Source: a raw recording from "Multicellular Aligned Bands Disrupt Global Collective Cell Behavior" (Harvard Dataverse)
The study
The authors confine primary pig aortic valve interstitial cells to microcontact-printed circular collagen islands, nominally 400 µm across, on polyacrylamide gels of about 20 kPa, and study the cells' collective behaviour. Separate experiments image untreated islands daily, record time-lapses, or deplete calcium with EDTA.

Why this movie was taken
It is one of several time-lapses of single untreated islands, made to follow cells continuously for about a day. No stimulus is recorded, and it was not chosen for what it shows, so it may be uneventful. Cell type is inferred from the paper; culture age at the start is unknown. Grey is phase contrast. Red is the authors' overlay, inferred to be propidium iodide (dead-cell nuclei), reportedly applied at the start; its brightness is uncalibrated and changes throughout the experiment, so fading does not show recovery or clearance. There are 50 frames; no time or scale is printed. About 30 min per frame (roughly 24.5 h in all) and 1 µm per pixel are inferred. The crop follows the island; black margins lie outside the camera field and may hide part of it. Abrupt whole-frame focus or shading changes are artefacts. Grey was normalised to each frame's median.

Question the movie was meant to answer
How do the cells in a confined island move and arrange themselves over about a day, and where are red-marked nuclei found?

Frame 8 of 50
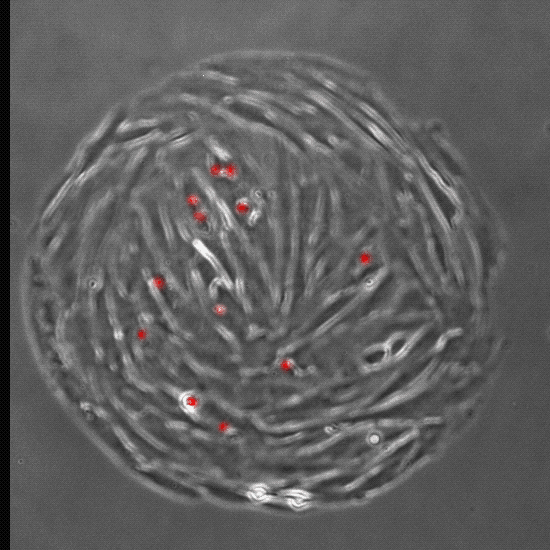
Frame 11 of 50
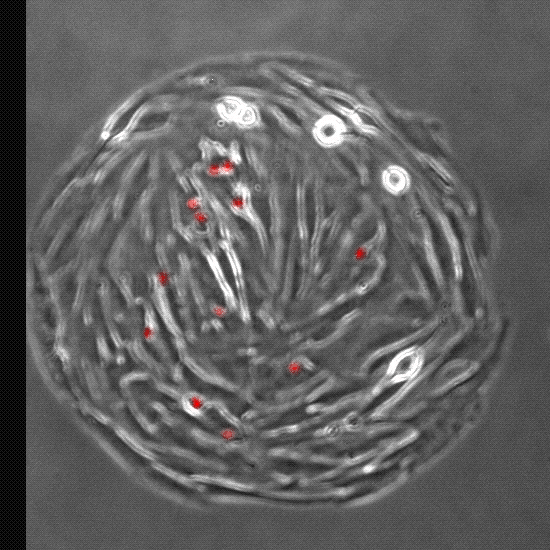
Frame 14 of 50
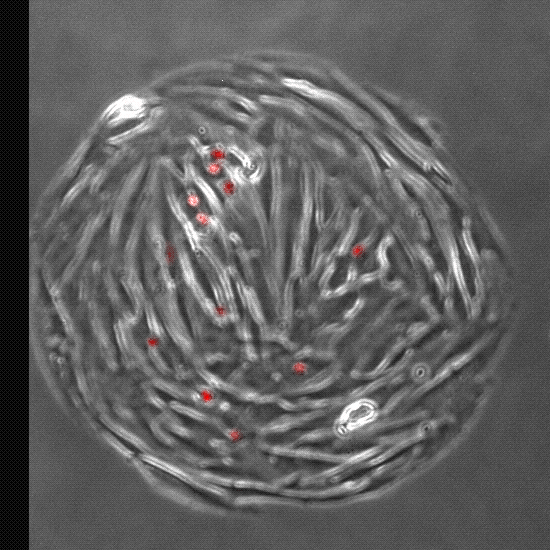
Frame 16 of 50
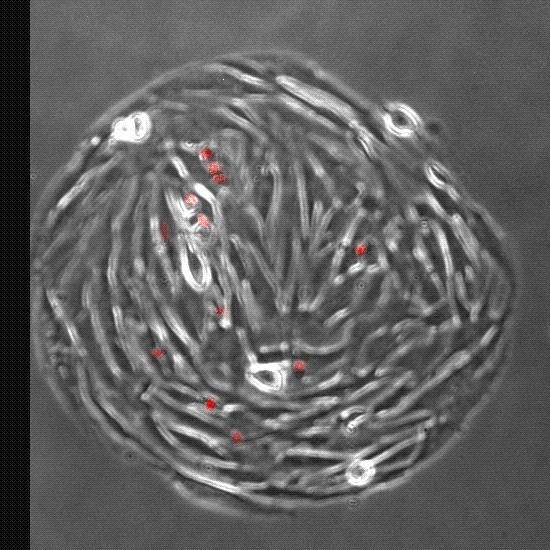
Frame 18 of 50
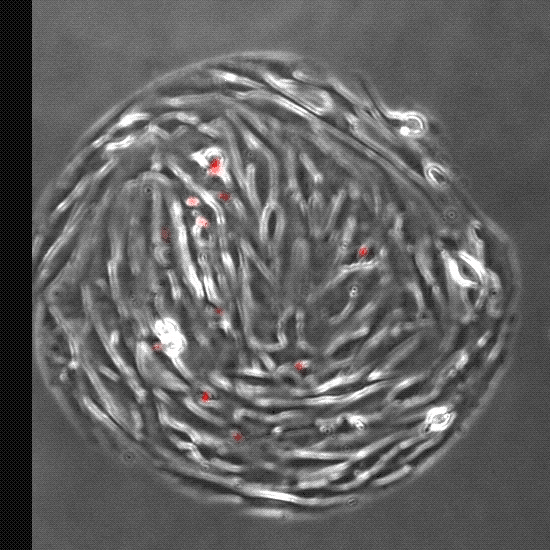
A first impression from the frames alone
A presumed corpse makes a long round trip, apparently at the tip of a living cell. Seen: the mark that starts at lower left moves roughly 80 µm toward the bottom centre by about frame 36. It then drifts back about 25 µm by frame 43, jumps about 40 µm further back at frame 44 and is soon lost. A second mark 25-40 µm away moves much less, so bulk tissue flow alone does not explain the trip. In frames 5-10 the mark lies beside or inside a rounded phase-bright body, and around frames 27-34 it sits at the end of a bright elongated cell. Inference: a motile neighbour may have engulfed or be towing the dead nucleus. Fibroblast-like cells can take up corpses, but uptake was not shown here. The dye gap at frames 22-24 weakens identity.

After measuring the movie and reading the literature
A dead nucleus wanders, partly returns, is lost
In a crowded disc of heart-valve cells, one of eleven dye-marked, presumed dead nuclei was found about 100 µm from its start, drifted about 35 µm back, then apparently jumped and was lost; what moved it was not shown, and nothing shows that a living cell ate or towed it.

Two limits come first. Texture tracking cannot settle whether this mark moved independently of the tissue: it beat the assumption of no motion in only 19 of 47 windows and 8 of 16 large moves. And no engulfment test is possible in this file.

Valve interstitial cells here form curved streams, with eleven red marks, presumed dead nuclei, tracked among them. One of the eleven, at lower left, is 48 px from its start at frame 20, 93 px at frame 26, and 120 px at frame 36: about 100 µm if the island is 400 µm. It then comes back 41 px by frame 43. In frame 44 the brightest mark lies 55 px further back, and from frame 45 nothing so bright remains.

Is it one object? It is the brightest mark in nearly all frames, and the count is eleven on both sides of the dye gap. Against this, 48 px were unseen, the jump is nearly twice the largest of 389 steps by other marks, and the object looks different in frame 44. Within continuous red, frames 26-43, its strict return is only 16 px; another mark has 54 px. The dramatic round trip depends on linking.

Does the tissue carry it? In frames 1-10 its path is nearer to local texture than to 97% of distant rings, though agreement varied with ring and masking. In frames 36-43 texture and two nearby marks were almost still while it moved (-35,-22) px. Given the weak method, and that still marks may be stuck down, this hints at independent motion but does not prove it.

Does a cell tow it? A rounded bright body accompanies it in frames 4-11 and a rod in 29-35, but contacts change side and no large bright body touches it in 39-43. One bright cell towing it throughout does not fit. A host too flat to see is not excluded.

The likeliest reading is a loosely held corpse shifted by neighbours and then lost; joined tracks are a serious rival. Wandering is not unusual: 5 of 11 marks return at least 40 px, though only this one exceeds 60. Three other movies show nothing as large, but their dye is almost absent in the later half.

The source paper could not be opened. Pushing of corpses by epithelial protrusions is known in zebrafish (PMC13522565), and uptake by fibroblasts is long known (PMC5712531). What remains new is at most one unproven example in valve cells.

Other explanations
1. Two or more nuclei linked as one, at the dye gap and/or frame 44: about 28%. For: unseen 48 px, mismatch of texture through the gap, 55 px jump and changed appearance. Against: brightest mark throughout, count of 11 on both sides, old place empty in frame 44.
2. Inside or firmly attached to a motile living cell: about 15%. For: rounded bright body in frames 4-11, rod in frames 29-35, bright cell beside it in 44. Against: contacts change side and no large body touches in 39-43; no cell outline or uptake marker. A flat, low-contrast host is not excluded.
3. Bulk tissue flow alone: about 5%. For: resembles part of frames 1-10; the flow method is weak, so the return does not firmly exclude it. Against: texture and nearby marks nearly still in frames 36-43; jump.
4. Stage drift, crop or overlay error: about 2%. Ten neighbours moved at most 11 px at frame 43-44.
The bright body may also be the dead cell's own remnant; compatible with the leading reading and not separately weighted.

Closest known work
Nearest opened: PMC13522565 (passages read): in zebrafish embryo epithelium, arm-like protrusions push apoptotic cells and disperse them without the corpses moving themselves. Same: dead cells displaced among living neighbours. Different: embryo epithelium with labelled actin; here valve interstitial cells in phase contrast and no protrusion resolved. Left as new: at most one unproven example in another cell type.
PMC5712531 (abstract passage read): fibroblasts and other non-professional cells can engulf apoptotic cells; no corpse path in the passage read.
PMC11390485 (passages read): hair follicle stem cells clear adjacent corpses, described as non-motile; no long transport in the passages read.
PMC5505699 (not opened): mitosis can drive cell-in-cell entry; a lead only for frames 4-11.
Searches in checks returned nothing on valve interstitial cells moving or engulfing corpses.

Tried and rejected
Texture flow as proof of independence: rejected after it beat stillness in only 19 of 47 windows, though a synthetic shift was recovered exactly, showing that the code works but cell texture changes too much. My earlier statement that the early leg matched texture almost exactly is withdrawn: it depended on ring and masking. My earlier statement that the return was independent of its surroundings is also withdrawn. Flow in frames 26-36 differs among rings, (+22,-14), (-5,-28), (+16,-13), and is not used. Whole-frame shifts of a few pixels cannot make the path. Uptake by the nearby granular body: red there is 30 in frame 45 against 118 for the mark in 44, so not supported. Nearest-bright-body segmentation is crude and was read with pictures.
Could processing have produced it? There is no evidence of projection or averaging. The crop follows the island, the overlay is re-thresholded, and red brightness is uncalibrated; these could not make one mark move while others stay, but the lost dye frames and possible out-of-focus loss could create a false link or a false disappearance. Dense red also hides the grey beneath the mark before the gap.

